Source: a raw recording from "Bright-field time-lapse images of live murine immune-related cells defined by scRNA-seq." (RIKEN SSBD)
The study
The depositors filmed single live mouse cells, isolated them with an automated cell picker and assigned each a type by single-cell RNA sequencing. One set covers three cell lines (T cell, leukemia, hematopoietic progenitor), imaged as a mixture (inferred from the file name); another covers primary blood CD4+ T, CD8+ T and B cells.

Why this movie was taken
It is one recording of many, collected to pair label-free movies with sequencing-defined cell types; it was not chosen for any event. This cell was assigned to the leukemia line. Greyscale bright field, one focal plane, Nikon Ti2-E inverted microscope, 20x objective; no fluorescent marker, and brightness is optical contrast that depends on focus. 30 frames, 1 min apart, 0 to 29 min. Single panel, 32 x 32 µm, enlarged 4x from 100 x 100 px (0.08 µm per pixel as shown), so fine detail is limited; fixed contrast, no frames dropped or averaged. The crop appears re-centred on the cell (inferred), so travel across the dish cannot be read. No treatment or stimulus is recorded; medium, temperature and substrate are unknown.

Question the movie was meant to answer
What do the shape, outline and internal texture of this cell look like over 29 min, and do they change?

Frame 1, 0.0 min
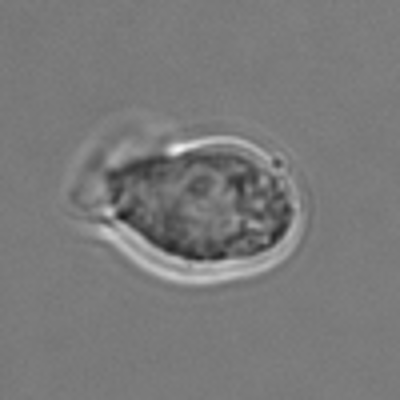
This is a single mouse leukemia-line cell, a blood-derived cell that carries a large nucleus, a modest cytoplasm packed with organelles, and an actin cortex beneath its membrane. In leukocytes generally, actin polymerising against the membrane pushes out thin protrusions, while myosin II contracts the cortex and holds in the rest of the body; when the two are segregated to opposite ends, the cell becomes polarised. With no label or recorded stimulus, the movie probes how far shape and internal organisation change spontaneously over half an hour.

The cell is already polarised rather than a resting sphere. Its body is pear-shaped, about 15 by 9 µm, and from the narrow end it spreads a faint, nearly organelle-free veil, which is probably an actin-filled lamellipodium or ruffle. That would make this end the front, although one frame cannot show whether the veil is extending or retracting. The opposite, rounded end holds coarse granular cytoplasm, probably vesicles and mitochondria gathered behind the nucleus. The smoother central zone is likely the nucleus, and the round dark spot inside it may be a nucleolus. The sharp, continuous margin and structured interior suggest an intact cell, with no blebbing or swelling that would suggest death.

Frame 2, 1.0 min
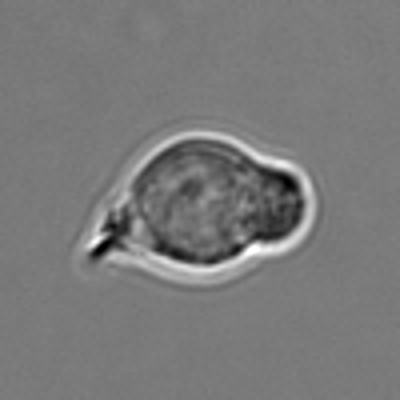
The cell has reorganised its cortex within one minute, pinching its body into two compartments and gathering in the veil. A shallow waist now separates a broad, rounded body from a knob about 6 µm wide that holds the dark, granular cytoplasm. Because the knob contains organelles, it is unlikely to be a fresh membrane bleb. A ring of myosin-driven tension probably narrows the cell just behind the nucleus, as leukocytes do when they form a uropod.

The nucleus now seems to fill most of the broad part, with a smooth curved edge toward the veil end and the dark, possible nucleolus still inside, so it is larger than the central zone I first described. The thin veil has been replaced by a short, dense spike, consistent with a lamellipodium folding or retracting, though some of the contrast may come from focus. If the veil is withdrawing, which end leads remains open: the spike could instead be a trailing attachment and the knob an advancing lobe.

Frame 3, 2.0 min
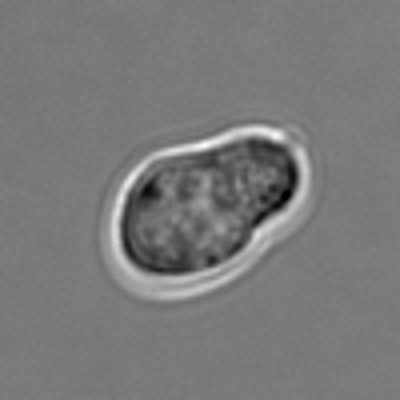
The cell has fully withdrawn its protrusion and closed that end under a smooth, rounded cortex, so it now carries no visible veil or spike. Going from veil to spike to nothing within two minutes fits disassembly of the actin in a lamellipodium, or release of a trailing attachment, with myosin tension drawing the slack membrane back in. A new dense patch just inside this end may be folded membrane or gathered organelles, though it could also be a structure moving into focus.

The neck has partly relaxed. The knob has broadened to about 7 µm, and its granules are more spread out, so the constriction is a passing contraction rather than a fixed uropod neck or a division furrow. The nuclear edge is no longer distinct. The body remains elongated at about 15 by 9 µm, so the cell keeps its long axis after losing its protrusion. This weakens my first reading of the veil end as a stable front.

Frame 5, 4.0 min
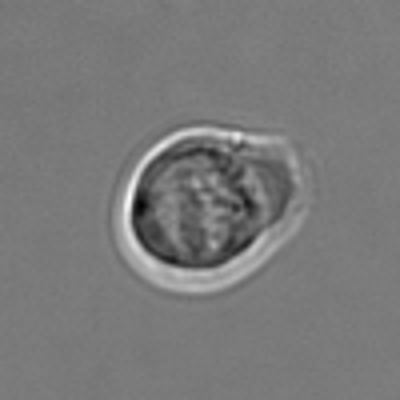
The cell has switched its protrusive activity to the opposite end, so the former granular knob now carries the thin veil. The waist smoothed away first, by 3 min, leaving a plain oval with granules still crowded at the knob end, as expected if the contractile ring lost tension. Within the next minute that end pushed out a pale, nearly organelle-free lobe about 3 µm long, while the body behind rounded up to about 11 µm. The granules now lie in a band across the lobe's base, probably because a dense actin meshwork excludes them.

The lobe's angular, faint margin favours an actin-driven lamellipodium over a bleb, which would normally be rounder, though one-minute sampling cannot exclude a bleb that later fills with actin. My comparison of the knob to a uropod now looks wrong; an advancing lobe fits better. Whether the cell actually moves that way cannot be judged in this re-centred crop. The two ends are apparently interchangeable, suggesting weak, unstable polarity.

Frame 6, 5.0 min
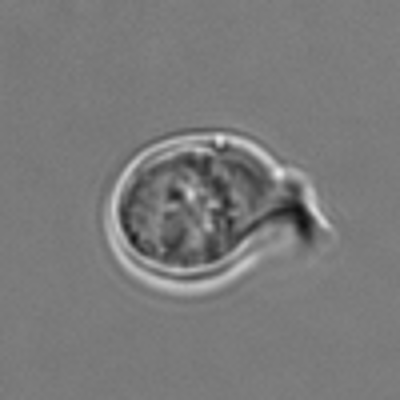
The cell has reshaped its broad lobe into a narrow, hooked stalk within one minute, so this protrusion did not persist as a steadily spreading front. One flank has drawn inward, leaving a neck about 3 µm across, and beyond it a dense process bends sideways to a thin tip, about 5 µm in all. Probably the lamellipodium folded or ruffled while cortical tension narrowed its base. The strong contrast suggests thicker, folded material, though lifting out of focus could add to it.

The granules remain in a band across the body, and the organelle-poor zone ahead of them now sits within the rounded outline. The lobe's base therefore seems to have merged with the body while its outer part was gathered into the stalk.

This resembles the veil-to-spike change at the opposite end during the first minute, and may be the start of another retraction. A trailing, uropod-like tail is equally possible, so I favoured an advancing lobe too firmly.

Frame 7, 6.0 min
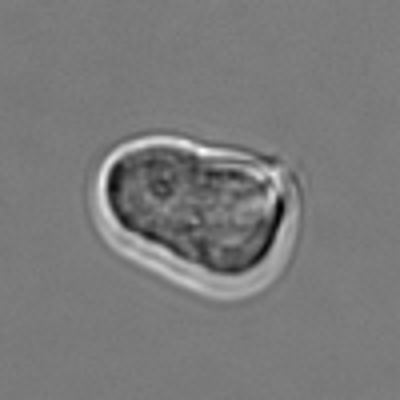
The cell has taken its hooked stalk back into the body within a minute, as I suspected it might, and now ends there in a blunt, smoothly rounded lobe about 9 µm wide. A small dense fold at one corner of this end, continuing as a double contour along the adjoining flank, is probably the last slack membrane being gathered in. This weakens the idea of a lasting uropod-like tail: both ends have now extended a protrusion, condensed it and absorbed it within a few minutes.

The body has also lengthened from its rounded form to roughly 15 µm, with a shallow indentation separating a narrower lobe at the end away from the former stalk. Cortical tension has probably shifted back to the mid-region, squeezing cytoplasm toward both ends. The granule band has dispersed, suggesting that the crowding depended on the protrusion. A dark ring in the narrower lobe may be a nucleolus or a vesicle; rolling of the cell could also have brought it into focus.

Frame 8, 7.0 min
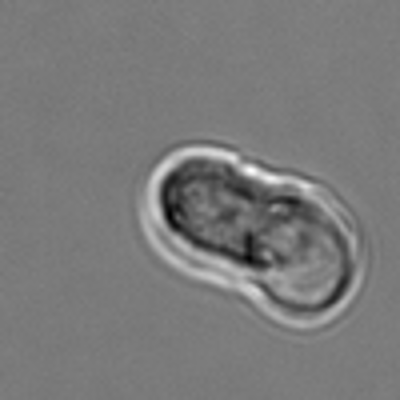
The cell has tightened its mid-region into a distinct waist on both flanks, turning the one-sided indentation into a two-lobed shape and lengthening to about 17 µm. This supports contraction around the middle, probably by cortical myosin, squeezing cytoplasm toward both ends. The lobe at the former stalk end now bulges as a smooth dome about 8 µm wide, with a paler interior, while dark, granular material is concentrated in the narrower lobe and at the waist.

The pale dome could be cytoplasm pushed forward by pressure with few organelles in it, or the nucleus shifted into that lobe; without a DNA label, I cannot tell. A short dark bar at the waist may be creased cortex or trapped organelles. The corner fold has flattened to a thin contour along the dome's flank, consistent with the lobe taking up slack membrane. The waist looks like a cleavage furrow, but an earlier one relaxed and no separated chromosomes are visible, so a passing contraction remains likelier.

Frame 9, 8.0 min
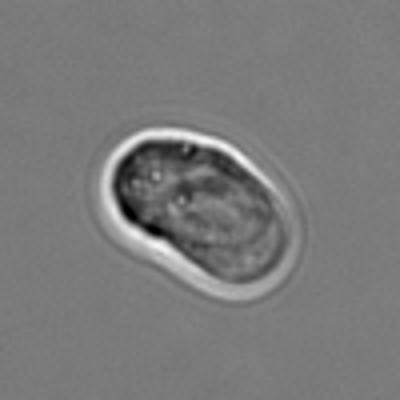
The cell has let its waist relax within a minute, again returning to a single, slightly bean-shaped body about 15 µm long and 9 µm wide. One flank is now nearly smooth and the other keeps only a shallow hollow. This second release of a constriction argues further against division and fits a cortical contraction that builds and fades, probably as myosin tension drops or redistributes. The dark bar at the waist has vanished, as a crease would when the cortex slackens, although dense patches remain beside the hollow.

Inside, the cell appears more clearly sorted. Small, refractile granules, probably vesicles or lipid droplets, lie in the lobe away from the former stalk, while a smoother oval zone, plausibly the nucleus, spans the middle and extends into the former dome. A curved contour separates it from a thin pale cap, so the dome may have held both nucleus and organelle-poor cytoplasm. Rolling or refocusing could also have revealed these structures. Neither end carries a visible protrusion.

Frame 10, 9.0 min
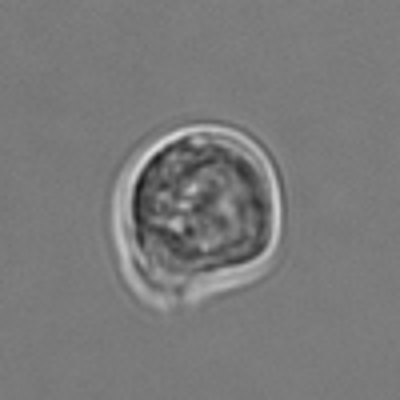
The cell has shortened into a nearly round body about 11 µm across and extended a new pale protrusion, much as it did at 4 min. Rounding probably reflects cortical tension becoming more even after the mid-body contraction faded. The old elongated and new rounded shapes could enclose similar volumes, so no swelling is needed.

The organelle-poor protrusion tapers about 3 µm from the body to a faint tip. A dark, curved boundary at its base separates it from the granular cytoplasm, again suggesting an actin-rich lamellipodium or ruffle. If the cell has not rolled, it emerges near the formerly hollow flank rather than from either pole, so the earlier picture of two interchangeable ends is too simple: protrusion sites may also arise on the sides.

Refractile granules now lie closer together beside the smoother, probable nuclear zone, perhaps packed together by the shortening. Rotation or a focus change could explain part of both rearrangements.

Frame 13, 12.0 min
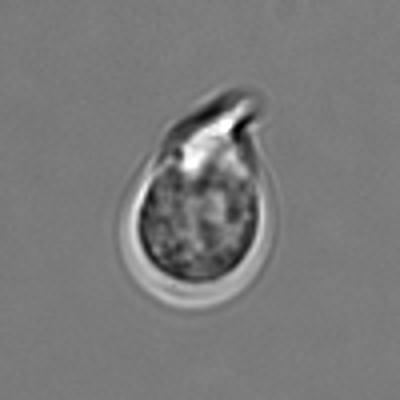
The cell has run through another cycle of protrusion and withdrawal, then moved its protrusive activity to the opposite pole. The pale protrusion first narrowed into an irregular, organelle-poor stalk at 10 min, drawing the body into a pear. By 11 min it had been absorbed, leaving a smooth, tapered end filled with pale cytoplasm. Meanwhile the opposite cortex became thick and uneven, and by 12 min that end had raised a dense, angular fold reaching about 6 µm beyond a rounded body.

This order suggests that the two ends compete, perhaps for actin regulators or through membrane tension, so one end is released as the other fades. The new structure is probably an actin-rich ruffle standing up from the surface; its intense contrast partly reflects thickness or height. Rolling could have helped change its position, but the uneven cortex at 11 min favours local growth. No thin veil was sampled beforehand, so a dense fold need not mark retraction, as I had supposed.

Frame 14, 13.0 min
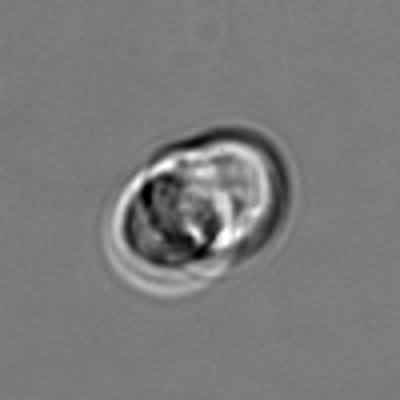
The cell has replaced its angular fold with a broad, rounded lobe about 8 µm wide, so this protrusion probably filled with cytoplasm instead of being simply absorbed. The lobe contains mottled material, unlike the earlier organelle-poor veils, and the whole cell is now a two-lobed oval about 14 by 10 µm. Cortical tension in the other lobe could have driven cytoplasm, perhaps with part of the nucleus, into the fold's base and smoothed out its membrane.

A notch on one flank, a shallower hollow opposite, and dense, streaked material at the junction suggest a creased cortex, or one lobe overlapping the other. The two lobes have opposite edge contrast, as the fold and body did at 12 min, so they probably lie at different heights. The cell may therefore be tilted, and rolling could account for some of the apparent broadening. Height may also explain more of the fold's intense contrast than I allowed. Division remains possible but unsupported, as no separated chromosomes are visible.

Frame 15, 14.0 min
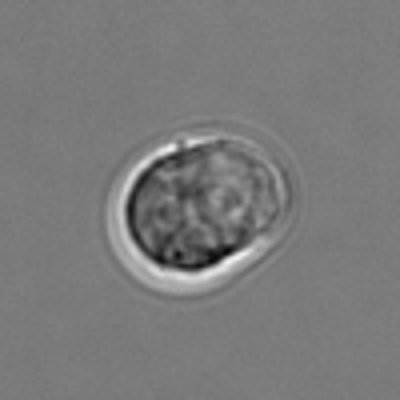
The cell has merged its two lobes into one smooth oval about 13 by 10 µm, losing the notch, the opposite hollow and the dense streaks between them. A crease or overlap would vanish this way as the cortex slackened and cytoplasm evened out, so this is a third constriction released without division. The edge contrast of the two lobes also matches much better now, suggesting that the raised lobe has settled to nearly the same height as the body. Tilt therefore probably explains much of the dark streaking at 13 min, and I may have overread it as creased cortex.

The former lobe's end keeps a fainter margin and a narrow crescent beneath it, perhaps thin cytoplasm left from the protrusion or a part still slightly out of focus. With the cell flatter in focus, its interior shows several rounded, mottled zones. The largest, next to the crescent, encloses a ring that could be a nucleolus within the nucleus, but vesicles are equally possible.

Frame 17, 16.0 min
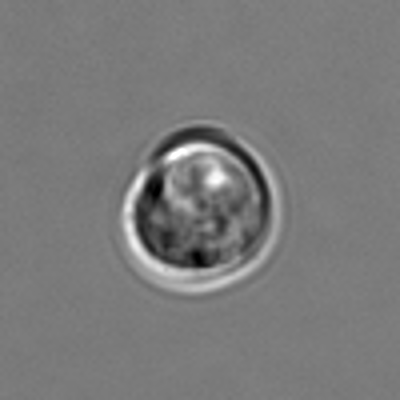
The cell has rounded up, put out a slender process and lost it again within two minutes. By 15 min the body was nearly circular, about 11 µm across, and a narrow spike with a faint veil beside it reached 3 to 4 µm from the former lobe's end. That makes the faint crescent seen there at 14 min more likely to have been thin cytoplasm at a protrusive site. Actin bundling or membrane folding probably formed the spike, and the body's rounding suggests more even cortical tension.

At 16 min no spike remains. Instead, a broad, smooth dome caps the rounded body, bounded by a notch and a dense patch on one side. The cell may have absorbed the spike into this dome, or rolled so that the protrusion now points along the viewing axis. The dome's reversed edge contrast suggests a different height, so its rim and the bright internal spot may be partly optical rather than new organelles.

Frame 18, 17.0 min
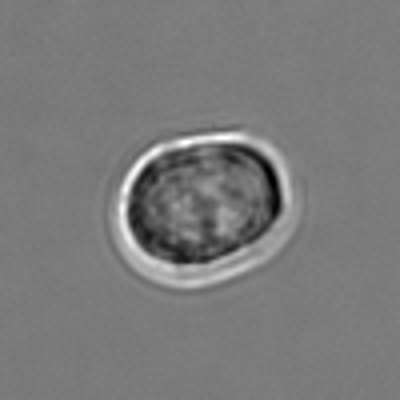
The cell has absorbed its dome and settled into a smooth oval about 12 by 9.5 µm, another protrusion lost within a minute. The notch and its dense patch are gone, and the former dome end is now a gently flattened flank, so the long axis runs roughly across the earlier body-to-dome direction. Cortical tension may have drawn in the slack membrane and pushed cytoplasm sideways, although a cell rolling to show a different profile would look similar.

The margin no longer has reversed contrast and the bright internal spot has vanished, which supports my suspicion that height produced much of both. Inside, a paler, mottled central zone lies within a darker rim, possibly the nucleus surrounded by organelles, but no nuclear edge is clear. Dark granules that were crowded to one side at 16 min are now spread almost evenly, as expected if the cell has levelled or its contents have remixed. A dense crescent lines one end. The pale band about 2 µm wide along the flank opposite the former dome has edged this side of the cell before, so it is an optical halo rather than thin cytoplasm at a new protrusive site.

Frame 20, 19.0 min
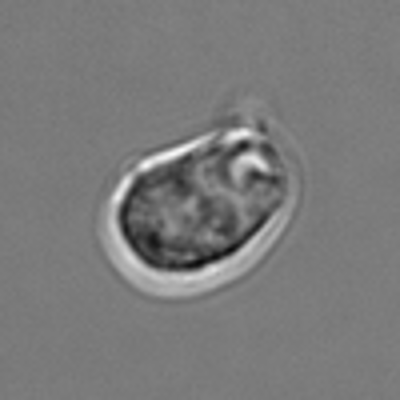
The cell has resumed protruding on the same broad side that bore the fold, spike and dome between 12 and 16 min, near where the dense crescent lay at 17 min. By 18 min the crescent had thinned and a pale rim roughly 1 µm wide separated the granular interior from that margin. Cortical actin may have been building there, but the outline on the opposite side became double at the same time, so a change of focus or height probably accounts for part of the rim. Within the next minute the body lengthened to about 14 by 9 µm, and this end became uneven, with dark folds and a faint veil reaching 2 to 3 µm beyond it. Local actin-driven ruffling is likely, although tilting could contribute.

Just inside the folds is a bright, curved structure about 3 µm across. It may be a cupped ruffle seen from above, or a fluid-filled vacuole such as a macropinosome, but no cup was seen closing, and the bright spot at 16 min proved fleeting. A pale arc behind it could mark the nuclear edge or the lobe's base.

The return of ruffling to this side suggests that it stays more prone to protrude even after the outline smooths over, unless the cell has rolled.

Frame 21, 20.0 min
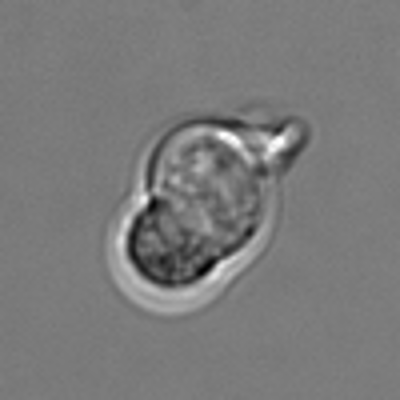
The cell has pinched its middle again, while the ruffling at one end has condensed into a thick process. The former oval is now two lobes about 14 µm long in all: a notch with a dense patch cuts into one flank, with a shallower hollow opposite. Cortical myosin is probably tightening here for a fourth time. With no separated chromosomes visible, and earlier waists having relaxed, division remains unlikely.

The process is about 2 µm wide, reaches 4 to 5 µm beyond the larger lobe and is joined to it by a thin membrane web, as expected if folded ruffles were gathered together. The bright curved structure inside this end has gone, so a fold or cupped ruffle now seems likelier than a vacuole.

Dark granular cytoplasm fills the smaller lobe; the larger one is paler and finely mottled, and may hold much of the nucleus. Their opposite edge contrast suggests different heights, so tilting may exaggerate both the waist and this sorting. The arrangement resembles that at 1 min, so waist and spike may form together, perhaps through shared cortical contraction.

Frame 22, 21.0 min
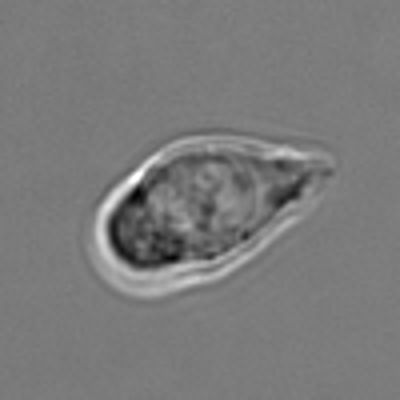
The cell has stretched into a teardrop about 18 µm long, drawing its thick process and membrane web into one continuous taper as the waist relaxes. The lobes now share an almost straight outline, with only slight hollows and a dense patch left where the notch was. This fourth constriction has therefore also eased without division. Cytoplasm probably flowed into the base of the process as mid-body tension fell. Alternatively, the tip may be stuck to the dish while the body pulls away, but substrate contact is not visible.

The reversed edge contrast of the larger lobe has gone, so the cell probably lies more level, although its bright edge still fades from the rounded end toward the taper and some tilt may remain. Dark granules still crowd the rounded end, so tilting is unlikely to explain all of this sorting. A pale arc at the taper's base may be the nuclear edge, with a small ring behind it as a possible nucleolus. Dark streaks converging on the tip could be remaining folds. This restores the pear-like polarity seen at the start, but does not show which end leads.

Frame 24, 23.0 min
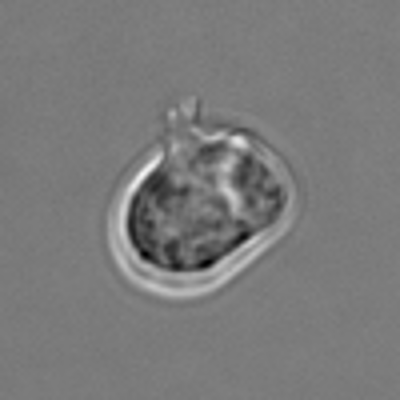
The cell has turned its tapered end into a broad lobe, then shortened and begun protruding from a flank. By 22 min it was still about 18 µm long, but the taper had become a smooth, pale dome. Cytoplasm therefore probably inflated the tip, rather than the tip simply recoiling. This gives little support to my suggestion that it was being held to the dish. The dome's reversed edge contrast suggests that it lay at a different height from the granular end, so tilt may add to its width and paleness.

Within the next minute, the body contracted to about 13 µm, and a pale, organelle-poor process with short prongs reached roughly 4 µm from the flank, near shallow indentations seen at 22 min. Actin-driven ruffling, perhaps where the cortex was creased, is likely. The process lies well off the long axis but still on the side that has protruded since 12 min, so the site seems to wander over one broad region rather than being fixed to a pole, unless the cell rolled.

Granular material now also fills the former dome. A bright, curved seam about 5 µm long sets that lobe apart, probably a fold or overlap between lobes; with no separated chromosomes visible, it is not evidence of division.

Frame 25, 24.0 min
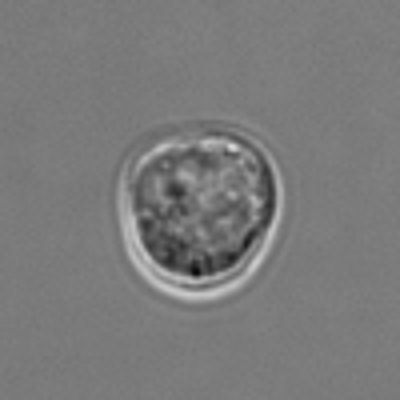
The cell has withdrawn its flank process and drawn its side lobe into the body, becoming a nearly round cell about 11 µm across. Cortical tension has probably evened out around the surface as the protrusion's actin disassembled, as in earlier rounding episodes. Only a slight dimple and a small bright patch remain near the process's former base, perhaps the last folded membrane. This prong-bearing process was therefore as short-lived as the others.

The long seam has broken into a row of bright specks closer to the margin, with a dark crescent under 2 µm wide outside it. That fits the lobe flattening against the body and supports a fold or overlap at its base, further weakening division. The cell could instead have turned its long axis toward the viewer, hiding both lobe and process.

Dark granules stay crowded opposite the former process, while the centre is paler and mottled. A dark spot about 1.5 µm wide within it may be a nucleolus, but no nuclear edge is clear.

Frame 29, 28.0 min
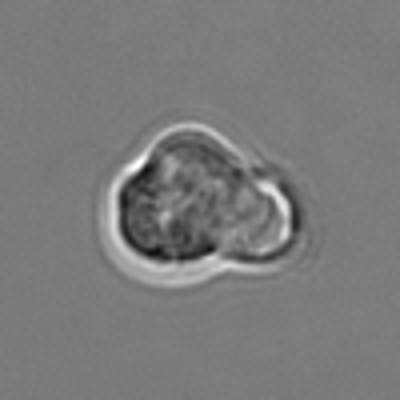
The cell has paused, then spread a veil and turned that region into a thick lobe. From 24 to 26 min its outline changed only from nearly round to an egg shape about 12 by 10 µm, with no clear protrusion, while the crowded granules became more evenly spread. At 25 min the edge contrast reversed on the side away from the granules, so that side may have risen or tilted and the pause may be less complete than the outline suggests. By 27 min a ruffled, organelle-poor veil reached 3 to 4 µm from a round body on that side, across a base about 7 µm wide. This fits actin-driven spreading from a broad patch of cortex, and again it lies on the side that has protruded since 12 min.

Within another minute the veil was replaced by a pale, finely mottled lobe about 6 µm wide, making the cell about 15 µm long. Cytoplasm probably flowed into the veil's base as cortical tension rose elsewhere: one notch sets off the lobe, and a second indentation gives the body a separate dome. The lobe's bright inner rim suggests a different height, so tilt may exaggerate its separation.

Several indentations fit patchy cortical contraction better than a single division furrow. The dark spot at 24 min cannot be followed afterward, so calling it a nucleolus is not well supported.

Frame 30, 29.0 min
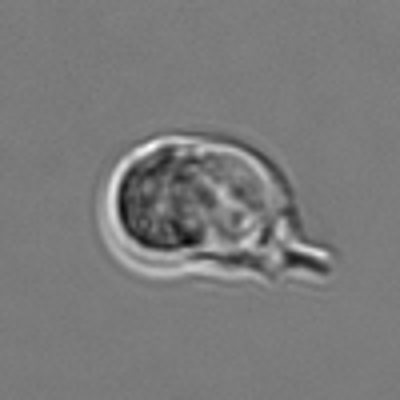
The cell has smoothed its lobe and side dome into one continuous body and thrown out a stiff-looking process in a minute. The process, about 4 µm long and 2 µm wide, leaves a corner of the former lobe's end, making the cell about 18 µm long. Dense streaks along the adjoining flank and small folds at its base suggest gathered membrane and cortex, perhaps around bundled actin. It could be a collapsing ruffle or a retraction tail; without a view of substrate contact, I cannot tell.

The notches have mostly relaxed, so the indentations at 28 min were again passing contractions rather than division. Because this process appears as they fade, my suggestion at 20 min that waist and spike form together is weakened.

Dark granules remain opposite the process, while the pale, mottled half may hold part of the nucleus. Since 12 min every clear protrusion has come from this same half of the cell, within an arc of about 125°, although none has lasted more than a few minutes. If the cell has not rolled, it therefore keeps a loose polarity that outlives its individual protrusions. At 29 min it is still remodelling, with an intact margin.

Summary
This leukemia-line cell continually remodelled its surface, and no single protrusion lasted more than a few minutes. Probably, actin polymerisation pushed out thin veils and processes while myosin-driven cortical tension gathered them in, pinched the body or rounded it; neither protein was labelled. The cell began pear-shaped with a veil (0 min), condensed that into a spike (1 min) and lost it by 2 min. It protruded from the opposite end at 4–5 min, withdrew by 6 min, and used a flank at 9–10 min. From 12 min its behaviour was less scattered: the protrusions at 12, 15, 19–21, 23, 27 and 29 min all came from one side, within an arc of about 125°. Some were absorbed; others apparently filled with cytoplasm and became lobes (13, 22, 28 min). Waists appeared near 1, 7, 13 and 20 min, and several notches at 28 min. Each relaxed within a minute or two, so division is not supported. Between these episodes the body became an oval or rounded to about 11 µm, with its quietest spell at 24–26 min. It ended about 18 µm long with a stiff-looking process and an intact margin.

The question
The movie answers this partly: clearly for shape and outline, less so for internal texture. The cell changed between pear (0 min), bean or two-lobed body (6, 7, 13, 20 min), smooth oval (14, 17 min), near-circle (15, 24 min) and process-bearing forms (5, 20, 29 min), often within a minute. Its outline alternated between smooth, notched and ruffled. Its interior stayed granular and mottled, with dark granules sometimes crowded into one lobe (20, 21, 29 min) and sometimes dispersed (17, 18, 26 min). Tilt and focus alter this texture: internal contrast was highest at 12, 13 and 16 min, when part of the edge reversed its contrast. No nucleus could be followed. One cell cannot show what is typical of the line: of three other leukemia-line cells from the same dataset, one ruffled at changing sites, one stayed nearly round, and one carried a long stalk at one end.

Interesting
1. The cell formed waists at intervals of roughly 6–7 min. This could reflect a cortical contraction oscillator. Confidence is low: there were only four clear waists, picked by eye, tilt may exaggerate those at 13 and 20 min, and the depth of outline indentations over the whole movie showed no significant rhythm. Longer, faster three-dimensional imaging of a myosin reporter, with and without ROCK or myosin inhibition, would test it.

2. Protrusions seemed to have two fates: condensing and being absorbed (0–2, 4–6 min), or filling into lobes (12–13, 21–22, 27–28 min). The balance between cortical tension and local cortex strength might decide. I am fairly confident that both appearances occur, but less so that the lobes filled, because all three had reversed edge contrast and may be tilted, and blebs, which elsewhere grow within tens of seconds [PMC9337749], could form between frames. Actin and membrane reporters imaged every few seconds, while tension is altered, could separate filling from blebbing, folding and rolling.

3. From 12 min the cell kept a protrusive side, and in 15 of the 18 frames the dark granules lay toward the opposite side; in the other three (17, 18, 26 min) they were nearly even. Earlier, at 4 min, they banded a protrusion's base. The cell may therefore hold an internal axis that outlives each protrusion. In motile dendritic cells, lysosomes gather at the rear and support myosin II contraction there [PMC8184920]; whether these granules are lysosomes is unknown. Confidence is moderate, because tilt also darkens one end and rolling cannot be excluded. Labelling nucleus, centrosome and lysosomes would show whether that axis persists.

